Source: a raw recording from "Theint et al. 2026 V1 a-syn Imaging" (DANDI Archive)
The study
The authors inject primary visual cortex (V1) of Thy1-jRGECO1a mice with alpha-synuclein pre-formed fibrils, which seed aggregates, or a control solution, then image the awake mice through a cranial window over the following months, at rest and during visual stimulation.

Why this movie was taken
It is one of many recordings collected to compare neuronal activity between groups and over time; it was not chosen for what it shows and may be uneventful. The mouse is head-fixed before a black screen, 5 months after injection; the file does not say which injection it got. Two-photon imaging of upper-layer V1. jRGECO1a brightens in neurons and their processes when they fire; aggregates are not reported. Left: fluorescence, fixed contrast. Right: dF/F of the same field against each pixel's 30th percentile, 0% black to +60% white; faint flickering grain is photon noise. Pixels 1.1 µm. The clip is a 59.6 s excerpt, 150 frames 0.4 s apart, each averaging four raw frames, so fast events are blurred. Frames are rigidly aligned; motion in depth remains and bleaching is uncorrected. The picture may be rotated or mirrored.

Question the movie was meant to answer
What spontaneous activity, if any, occurs in this field without visual stimulation, where and when?

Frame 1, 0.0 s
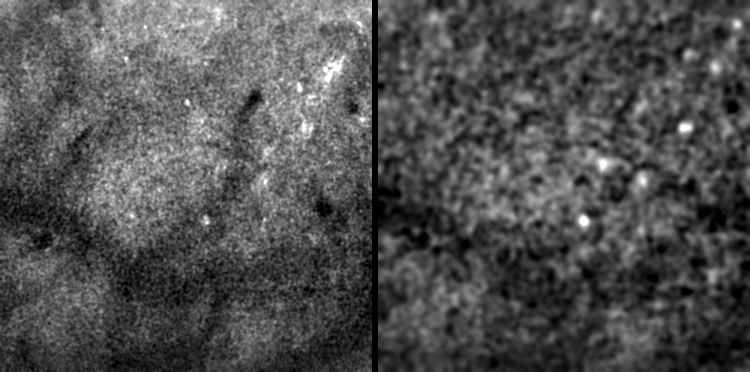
The tissue is upper-layer visual cortex of an awake mouse. Its excitatory neurons, of which 30-60% express the sensor in published Thy1-jRGECO1a lines (PMC6181368), sit in a dense felt of dendrites and axons, the neuropil. When a neuron fires, calcium enters through voltage-gated channels, binds jRGECO1a and brightens it. In those lines the signal halves within roughly 0.11-0.18 s of the last spikes (PMC6181368), so a short burst may fill only one of these 0.4 s frames, and a longer glow implies continued firing. Without patterned visual input, V1 is still driven by recurrent connections, thalamic input and arousal or movement signals. Alpha-synuclein is mainly presynaptic, and fibril seeds can recruit the endogenous protein into aggregates, which could change synaptic drive and excitability. The recording samples resting activity, but this animal's treatment is unknown.

At the outset the network looks active. The neuropil glows about a fifth above its baseline across the whole field, most in the paler central tissue, so many axons and dendrites probably hold calcium together. On top of it several compact sites about 8-14 µm wide, near and beyond the centre, stand well above their own baselines in raw fluorescence and dF/F; they are probably small somata or thick cross-cut processes. Unlabelled vessels probably account for the dark streaks and holes. One frame cannot separate firing from a small shift in depth; a rise and decay at the same sites would support firing.

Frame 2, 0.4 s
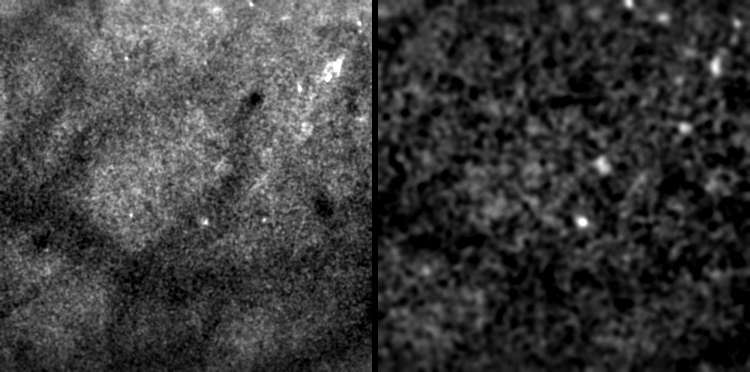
The shared activity in the neuropil is already waning, while the most active neurons keep firing. The neuropil falls from about 19% to 9% above baseline within 0.4 s, everywhere at once, as synaptic and axonal drive eases and jRGECO1a releases its calcium. Four compact sites stay bright through this fall: the strongest one near the centre, its neighbour beside the vessel, one beyond the vessel and one in the large upper-right structure. Signals that outlast the sensor's fast decay suggest these neurons or processes are still spiking.

A fifth site, right of centre, drops to about half and leaves a faint oblique process in its place, so it may be a dendrite whose brief burst has ended. New spots near the upper edge show in this frame only, too briefly to call. The fine steady points keep their brightness and the vessel keeps its place, which argues against a jump in depth as the cause, though a small movement of the awake animal cannot be excluded.

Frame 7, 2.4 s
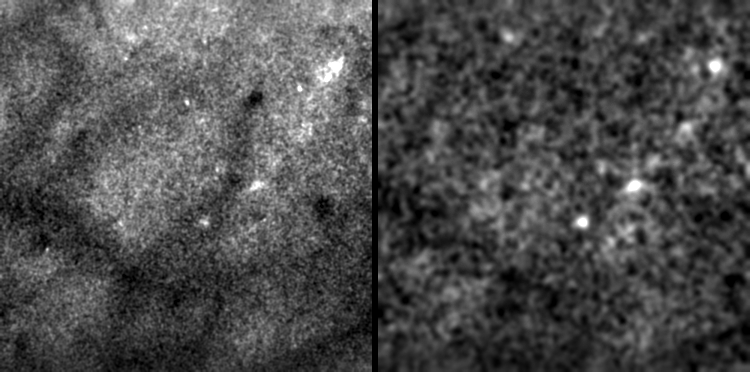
A neuron or dendritic segment right of centre begins to fire. It is at baseline at 2.0 s and about 60% brighter at 2.4 s, in both raw fluorescence and dF/F, close to the faint oblique process seen at 0.4 s. Nothing around it changes shape, so calcium entry is the likely cause.

The sites already active keep going: the central one stays near its maximum for the whole interval, and the one beyond the vessel, raised since the start, is brightest around 1.2-2.0 s and slightly weaker by 2.4 s. Glows lasting more than two seconds need repeated spikes, given how fast this sensor clears. At 1.6 s a compact site in the upper field and a thin process left of centre each light up for one frame, as expected from a short burst in a cell body and in a dendrite or axon.

The neuropil dips at 1.2 s and then climbs to roughly 16% above baseline by 2.4 s over the whole field, the newly firing site joining at the top of this rise. Shared input, perhaps tied to arousal, could drive both.

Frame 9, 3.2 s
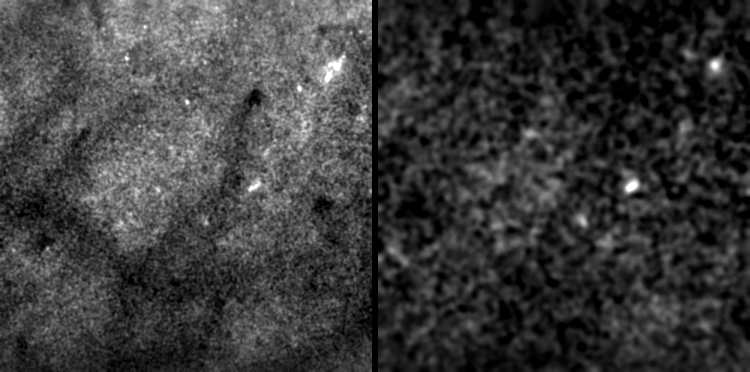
The shared activity is subsiding while individual neurons continue. The neuropil falls by nearly half from its level at 2.4 s, most in the upper field and toward the upper right and least in the paler central tissue, which keeps a faint patch. Such an uneven fall suits synaptic drive fading at different rates across the field.

The neuron or dendritic segment right of centre stays about 70% above baseline at 2.8 and 3.2 s and shows as a short oblique rod, so it is probably still spiking and may be a process running partly in the plane. The site in the large upper-right structure also holds.

The central site is leaving its plateau: it weakens at 2.8 s and is at about half its peak by 3.2 s, and the one beyond the vessel declines with it. A graded fall at unchanged positions is what calcium leaving jRGECO1a would give as spiking slows. The steady points show no matching change, so a shift in depth is not needed to explain the dimming.

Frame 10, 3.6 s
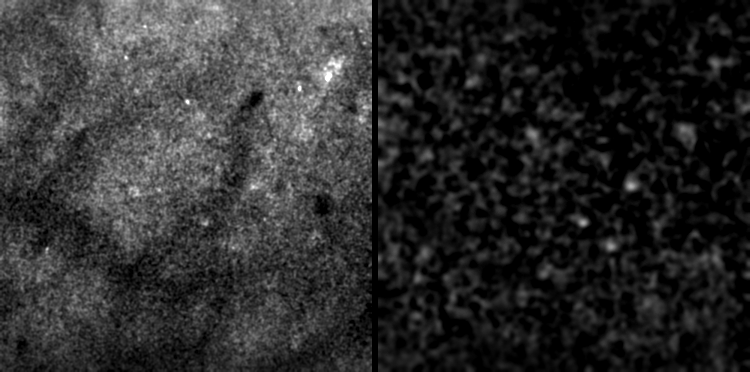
Firing is now easing in several neurons together with the neuropil. The neuron or dendritic segment right of centre loses about 40% of its signal within 0.4 s but is still clearly raised, a partial fall that fits calcium leaving jRGECO1a as its burst ends. The site in the large upper-right structure drops more steeply, from nearly 60% dF/F to about 20%. The central site, already down, holds at roughly half its peak, and the one beyond the vessel is faint, so the cells are not stopping in lockstep.

The neuropil falls by about half in the same step and the central patch largely vanishes. A common drive that weakens would release neurons and neuropil together. A change of focus would also dim them together, but the steady points keep their brightness, which favours the neural explanation.

A faint neighbour below the rod stands out in this frame alone, too briefly to call a transient.

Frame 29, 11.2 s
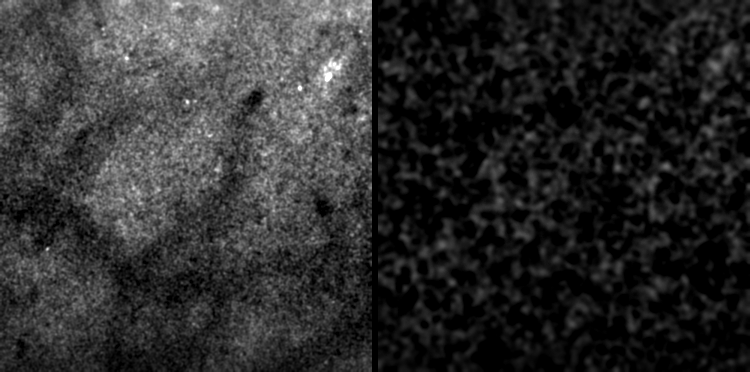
The network falls quiet: the shared activity ends, overshoots to a low and only slowly returns. The rod-like process right of centre and the central sites fade in steps and are at baseline by about 4.8-5.2 s, a graded decay that makes the earlier glow calcium rather than focus. The neuropil sinks about 10% below its usual level at 4.8 s, then recovers over some six seconds, starting in the lower field, to a weak, even level by 11.2 s.

The fine steady points do not dim with the neuropil. Blood absorbing light, or a loss of focus, should have dimmed both, so the dip is probably a real lull in synaptic and axonal activity. In other mice, arousal first depolarizes V1 and then hyperpolarizes it (PMC5883328), so the high start and the low that follows could be one arousal episode, though no behaviour is recorded here.

Around 8.8 s a site beside the vessel brightens for about a second and another to its right joins weakly, a possible brief burst. The upper-right structure rises a little by 11.2 s. No strong event follows the lull.

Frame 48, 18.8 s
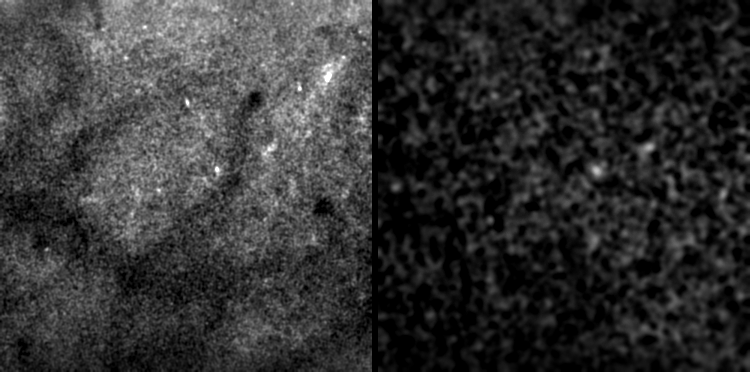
A soma-sized neuron beyond the vessel fires for about two seconds and others join it. It leaves baseline at 14.0 s, peaks more than 80% up at 15.2-15.6 s, halves by 16.0 s and is gone by 16.8 s. A neighbour about 30 µm away peaks first, at 14.8 s, and decays over the next second. At 15.2-15.6 s a cell about 200 µm away, at the left edge of the paler central tissue, lights too, and another beyond the vessel follows at 15.6 s. Different onsets with graded decays mark these as separate calcium transients; one shift in depth would have moved them together.

The neuropil dims after 11.2 s, rises across the field at 14.0 s with the first cell, stays up until 15.6 s and falls with the group. Shared synaptic drive, perhaps linked to arousal, could recruit neurons and neuropil together.

A cell beside the vessel then takes over, bright at 16.8 s and raised for some two seconds, longer than one brief burst would last. By 18.8 s the neuropil is climbing again and a site right of centre fires, its decay not yet seen.

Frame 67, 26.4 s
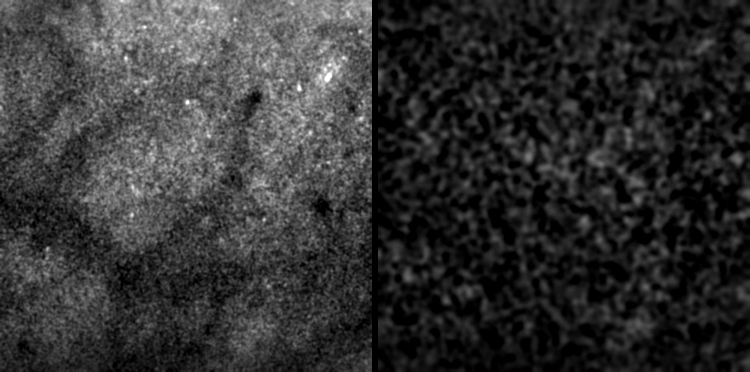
Several of the neurons active around 15 s fire again, twice. The neuropil peaks at 19.2 s, when the strong central site of the opening seconds lights weakly, and at 19.6 s the cell beyond the vessel flashes about 80% above baseline, with its close neighbour and, faintly, the cell at the left edge of the paler tissue. Most of this signal is gone by 20.0 s, as this fast sensor allows after a short burst.

At 24.0 s, on another neuropil rise, the left-edge cell and that neighbour light again, but the strong cell stays silent. Repeats with changing membership suit cells that share an input yet fire unreliably; a repeated excursion in depth should return the same set.

Two sites beside the vessel, some 20 µm apart, take turns: one is still fading at 19.2 s and rises again at 23.2-24.0 s, the other flashes at 20.0 and 22.4 s. They are probably two cells or processes. The opening central site is weakly raised from about 24.4 to 26.0 s. The neuropil is lowest between 20.4 and 21.2 s and is rising again by 26.4 s, with no strong site.

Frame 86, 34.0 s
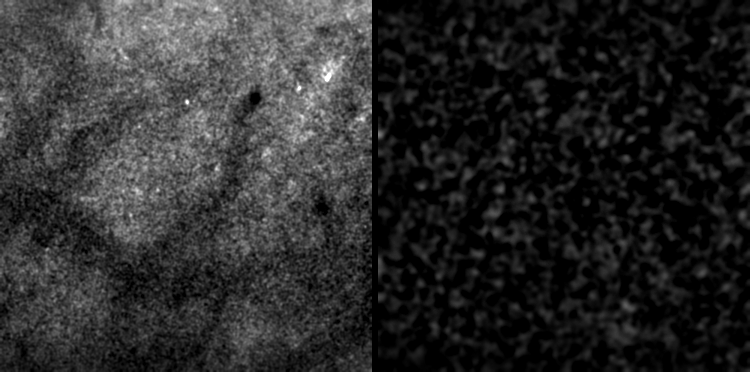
A succession of neurons fires as shared activity builds and then collapses. The first lies right against the vessel hole: it appears at 26.8 s, peaks about 70% above baseline at 27.2 s and fades over the next half second, one of the strongest events so far. A central cell beside the vessel then fires at 27.6 s and decays over about a second.

At 28.8 s its neighbour lights strongly, holds through 29.6 s and fades in steps, still weakly raised at 33.6 s and gone by 34.0 s. It outlasts the neuropil, which peaks at 28.4 s and collapses by 29.2 s, so this cell probably keeps spiking on its own. The site that dominated the opening seconds joins it from 28.8 to 30.0 s. A process at the lower edge also peaks at 28.8 s and is gone by 29.6 s; its elongated shape suggests a dendrite.

Beyond the vessel, one site is raised at 32.4-32.8 s and a stronger one peaks at 33.2 s, with a decay visible at 33.6 s, on a small neuropil rise. By 34.0 s the field is quiet.

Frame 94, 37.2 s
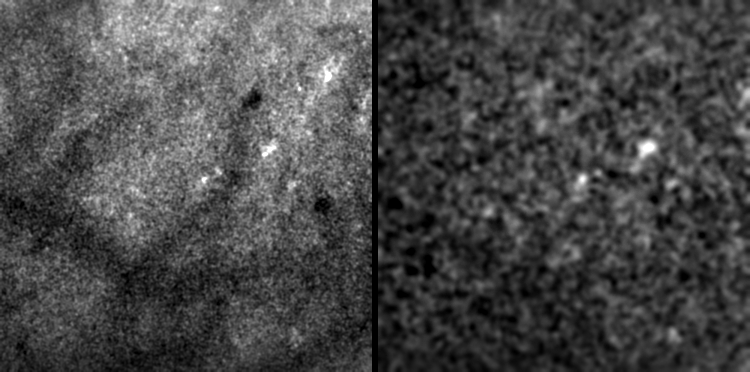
A field-wide burst of activity is under way. The neuropil, low until about 35.6 s, rises from 36.0 s in every part of the field and stands about 14% above baseline at 37.2 s. Synaptic and axonal drive has probably risen broadly, perhaps with arousal or movement, which the file does not report.

Individual neurons join at the steepest part of the rise. At 37.2 s a site beyond the vessel and another near the edge of the paler central tissue each jump about 50% above baseline within 0.4 s. Both had flashed earlier, at 18.8-19.2 s and around 27.6 s respectively, so they are probably known cells firing again. Two of the fine steady points dim for this one frame, but the rest keep their brightness, so a general shift in depth is not supported; the decay of the two new sites is not yet seen.

Earlier, a cell beside the vessel rises weakly at 36.0-36.4 s, and the frequently active cell beyond the vessel from 36.4 s, so a few neurons lead the main burst. A faint patch near the upper edge at 35.2 s is too weak to count.

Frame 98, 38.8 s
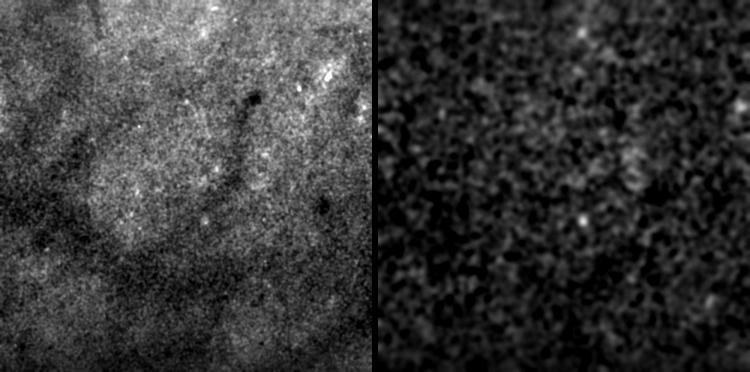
The field-wide burst peaks around 38.0 s and then wanes, with different neurons taking part at each step. The site beyond the vessel falls from about 50% to 20% between 37.2 and 37.6 s and keeps a weak tail, while its central partner halves and is gone by 38.0 s. Both falls suit jRGECO1a clearing calcium after a short burst.

Three more places join at the peak. The cell just left of the vessel, which was active at 28.8 s, flashes at 38.0 s and fades over the next two frames. The site just below it, the one that dominated the opening seconds, rises to more than 50% at 38.0 s and holds above 60% through 38.4 and 38.8 s, so it is probably still spiking. A two-lobed structure toward the upper edge is raised at 38.0-38.4 s and has faded by 38.8 s, and another site near the edge appears as it fades.

The neuropil drops by about half between 38.0 and 38.8 s as shared drive weakens. A faint ring beyond the vessel at 38.8 s, possibly a soma around its dim nucleus, barely exceeds noise.

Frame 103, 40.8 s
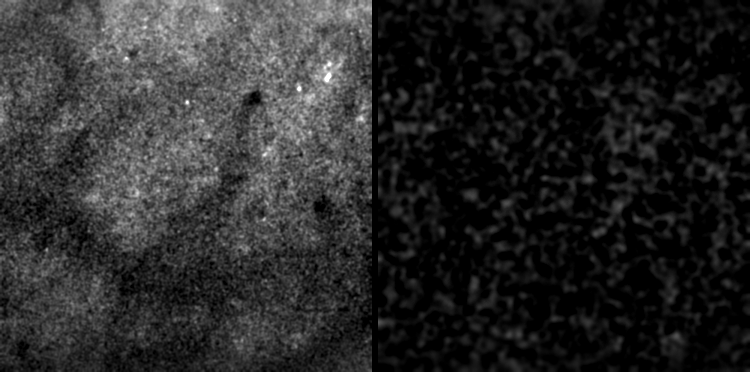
The burst dies away and the remaining neurons drop out one by one. The site below the centre, more than 60% up at 38.8 s, falls to about 20% by 39.2 s and to baseline by 39.6 s. That speed suits the end of spiking: in Thy1-jRGECO1a mice the signal halves in roughly 0.11-0.18 s (PMC6181368), so a missing long tail does not point to movement.

A site near the upper edge that appeared at 38.8 s stays raised at 39.2 s and weakens unevenly until 40.0 s. A separate compact site nearby, faintly active at 28.4 s, flashes about 40% above baseline at 39.6 s and is nearly gone at 40.0 s, probably a brief burst in another cell.

The neuropil declines unevenly, with a small pause around 40.0 s, and is low everywhere by 40.8 s, when no site stands out. The steady points keep their brightness as it falls, so waning shared activity explains the decline better than a changing plane.

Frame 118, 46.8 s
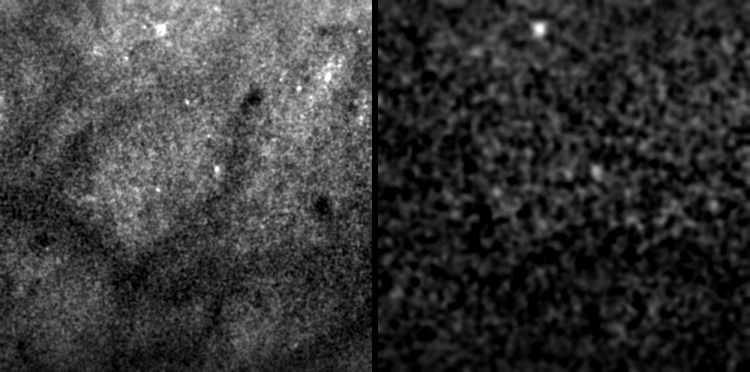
A soma-sized neuron near the upper edge fires as shared activity returns. It is faintly raised at 45.6 s, about 40% above baseline at 46.4 s and higher still at 46.8 s, in both raw fluorescence and dF/F, at the place that flashed at 39.6 s, so one cell is firing again. Its decay is not yet seen. The neuropil rises in two steps, a first peak at 45.6 s, a fall back by 46.4 s and a second rise at 46.8 s, stronger in the upper and middle field than below. The cell is already up in the trough between them, so the shared drive may help recruit it but does not set its timing alone.

Before this, with the neuropil low, two neurons fire alone. A central cell beside the vessel peaks at 42.8 s and fades in steps to baseline by 44.0 s. The frequently active cell beyond the vessel then rises at 44.0 s, peaks about 70% up at 44.4 s and is nearly gone by 45.2 s. Rise and decay at fixed places support two bursts. The central cell is active again at 46.8 s.

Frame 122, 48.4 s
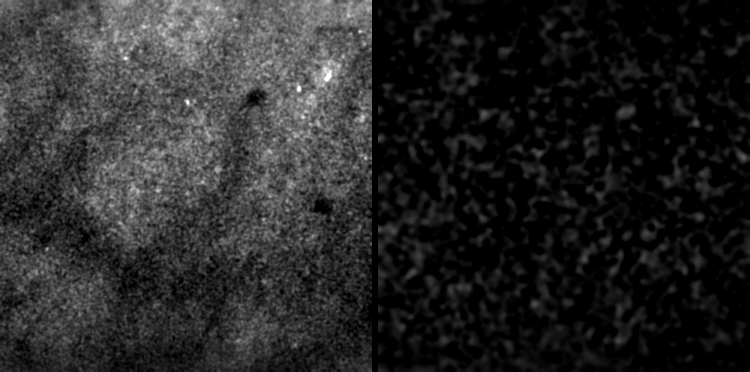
The neuron near the upper edge stops firing. It stays close to its peak at 47.2 s, dims through 47.6 and 48.0 s and is at baseline by 48.4 s, in both raw fluorescence and dF/F. A plateau of about a second and a stepwise fall are longer than one brief burst would leave in this fast sensor, so the cell probably spiked repeatedly and then slowed.

The central cell beside the vessel peaks at 47.2 s and loses nearly all its signal by 47.6 s. That is fast but within reach of jRGECO1a in these mice, so a short burst explains it.

The neuropil also peaks at 47.2 s, now including the lower field, then declines steadily to a very low level by 48.4 s, as waning shared synaptic activity would produce. The steady points keep their brightness through this fall, so movement is not needed to explain it. A short process beyond the vessel shows only at 48.0 s, too weakly to count.

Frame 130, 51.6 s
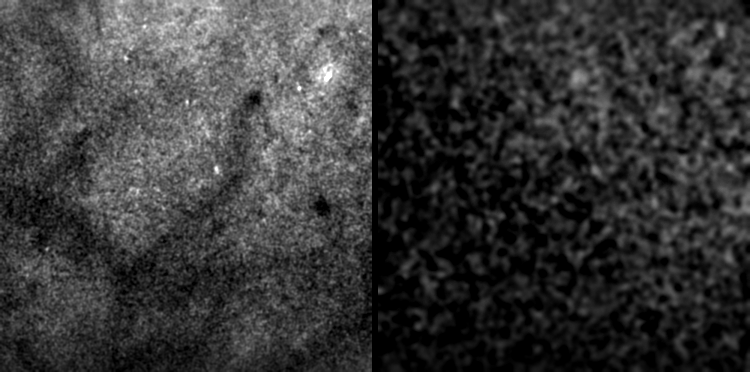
Shared synaptic and axonal activity builds again in the neuropil after about two seconds of quiet, though no neuron yet fires strongly. The neuropil stays low through 50.4 s, rises weakly by 51.2 s and more strongly by 51.6 s, mainly in the upper field and beyond the vessel, while the lower left lags. The uneven start suggests an input that reaches or drives parts of the field at different times. The steady points do not brighten with it, so it is probably neural, and its resemblance to the rise before 46.8 s makes a recurring input, perhaps tied to arousal, possible.

The frequently active cell beyond the vessel brightens weakly at 49.6 s, in raw fluorescence and dF/F, and is gone by 50.0 s, a possible short burst with the neuropil still quiet. The central cell beside the vessel is slightly brighter in raw fluorescence at 51.6 s, close to noise. A soft patch in the upper field barely exceeds the neuropil and may be the start of another event.

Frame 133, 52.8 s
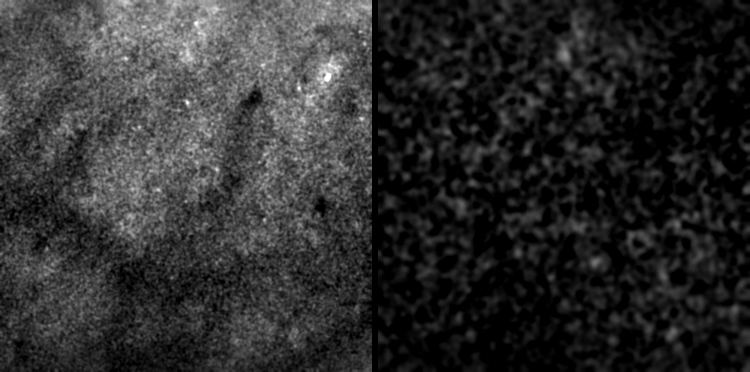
A compact group of neurons fires at the crest of the shared activity. The soft patch in the upper field becomes a bright site about 50% above baseline at 52.0 s, is half as bright at 52.4 s and is nearly gone at 52.8 s, as expected if calcium enters during a short burst and then leaves jRGECO1a. Two sites beyond the vessel flash with it at 52.0 s, with weak remnants at 52.4 s. A faint patch at 52.8 s lies slightly closer to the upper edge, so it is probably a neighbour.

Another cell in the lower right is already up at 52.0 s, peaks about 60% above baseline at 52.4 s and has largely cleared by 52.8 s. Its peak one frame later than the others marks it as a separate event.

The neuropil peaks at 52.0 s and then falls quickly, so shared input may have recruited the group. The steady points keep their brightness through the collapse, so fading synaptic and axonal activity explains it better than movement in depth.

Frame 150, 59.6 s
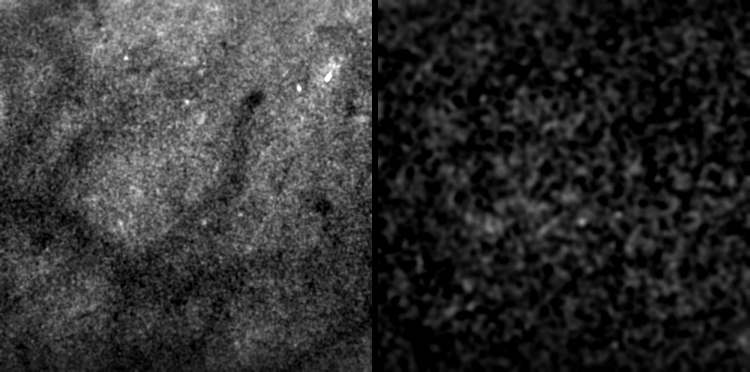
Activity thins out to isolated neurons in a quiet network. The central site of the opening seconds fires once more at 53.2 s, about 45% above baseline, just as the neuropil has collapsed. A second neuron, just left of the vessel, peaks about 60% up at 55.6 s, holds near 40% through 56.4 s and is gone by 56.8 s. Both events occur in low neuropil, so these cells can burst without a shared rise, and the second lasts long enough to need repeated spikes. A weak rise in the upper-right structure around 55.2-56.0 s may be another.

The neuropil sinks to one of its lowest levels by 57.2 s, then recovers weakly by 58.4 s and more strongly by 59.6 s, mainly in the paler central tissue. As with the dip at 4.8 s, the steady points do not follow it, so a lull in synaptic and axonal activity is the likelier cause, and the return argues against bleaching.

At 59.6 s two faint central sites appear without a visible decay, one of them the opening site. Overall, the movie shows sparse, mostly brief firing at recurring sites, tied loosely to field-wide neuropil waves.

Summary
Thy1-jRGECO1a reports calcium entering excitatory neurons and their processes as they fire. At rest, recurrent, thalamic and arousal inputs can recruit single cells or the shared neuropil. This field shows field-wide neuropil waves and sparse, mostly brief events at soma-sized sites (small somata or thick cross-cut processes).

The clip opens in a strong shared episode: the neuropil is about a fifth above baseline and several central sites fire until about 3.6 s, joined at 2.4 s by a rod-like process. All fade by about 5 s, when the neuropil dips about 10% below its usual level, then recovers over six seconds. A group beyond the vessel and at the left edge of the paler tissue fires from 14.0 to 16.4 s, partly again at 19.6 and 24.0 s. A cell against the vessel flashes at 27.2 s, a central cell from 28.8 s, and one beyond the vessel at 33.2 s. A second large neuropil burst peaks at 38.0 s with several sites. Single cells fire at 42.8 and 44.4 s, one near the upper edge at 46.4-48.0 s, a group at 52.0-52.4 s, and lone cells at 53.2 and 55.6 s. The neuropil dips again by 57.2 s and partly recovers.

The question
Yes: spontaneous activity occurs without visual stimulation. At a strict threshold that no equally large dimming reaches, about 77 local brightenings occur at about 43 places in 60 s, many lasting one frame. They lie mostly near and beyond the central vessel and in the upper field, and are most frequent in the first four seconds and around 38 s. The best evidence is graded rise and decay at fixed places: the cell beyond the vessel (14.0-16.4 s), the one against the vessel (26.8-27.6 s), the upper-edge cell (46.4-48.0 s) and the cell left of the vessel (55.6-56.4 s). The neuropil waves are probably neural too, because the fine steady points do not dim or brighten with them, as blood absorption or loss of focus should make them do. Slight depth movement cannot be excluded, and single-frame flashes are less certain. Nothing here indicates the treatment or shows altered excitability.

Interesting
1. One central site dominates the first 3.6 s and returns at 19.2, 24.4-26.0, 28.8-30.0, 38.0-38.8 and 53.2 s, and faintly at 59.6 s. It is probably one repeatedly active neuron (moderate confidence). Multi-plane imaging with a calcium-independent label would test this.

2. Local events favour raised neuropil: after the opening episode the neuropil averages about 5% above baseline at their peaks, against 2% for randomly shifted times, and it starts rising a second or more earlier. Shared, arousal-linked input could recruit individual neurons (moderate confidence for the coupling, low for arousal). In other mice arousal depolarizes and then hyperpolarizes V1 (PMC5883328), which would fit the high start and the dip at 4.8 s. Pupil, locomotion and depth tracking would test it.

3. Many fine points stay bright in raw fluorescence with no lasting dF/F while the neuropil waxes and wanes. They could be sensor protein held in lysosomes, which is known in Thy1-jRGECO1a mice (PMC6181368), or lipofuscin (moderate confidence). Emission spectra, imaging of non-expressing littermates and LAMP1 staining would distinguish these; phospho-synuclein staining could check whether they relate to pathology.

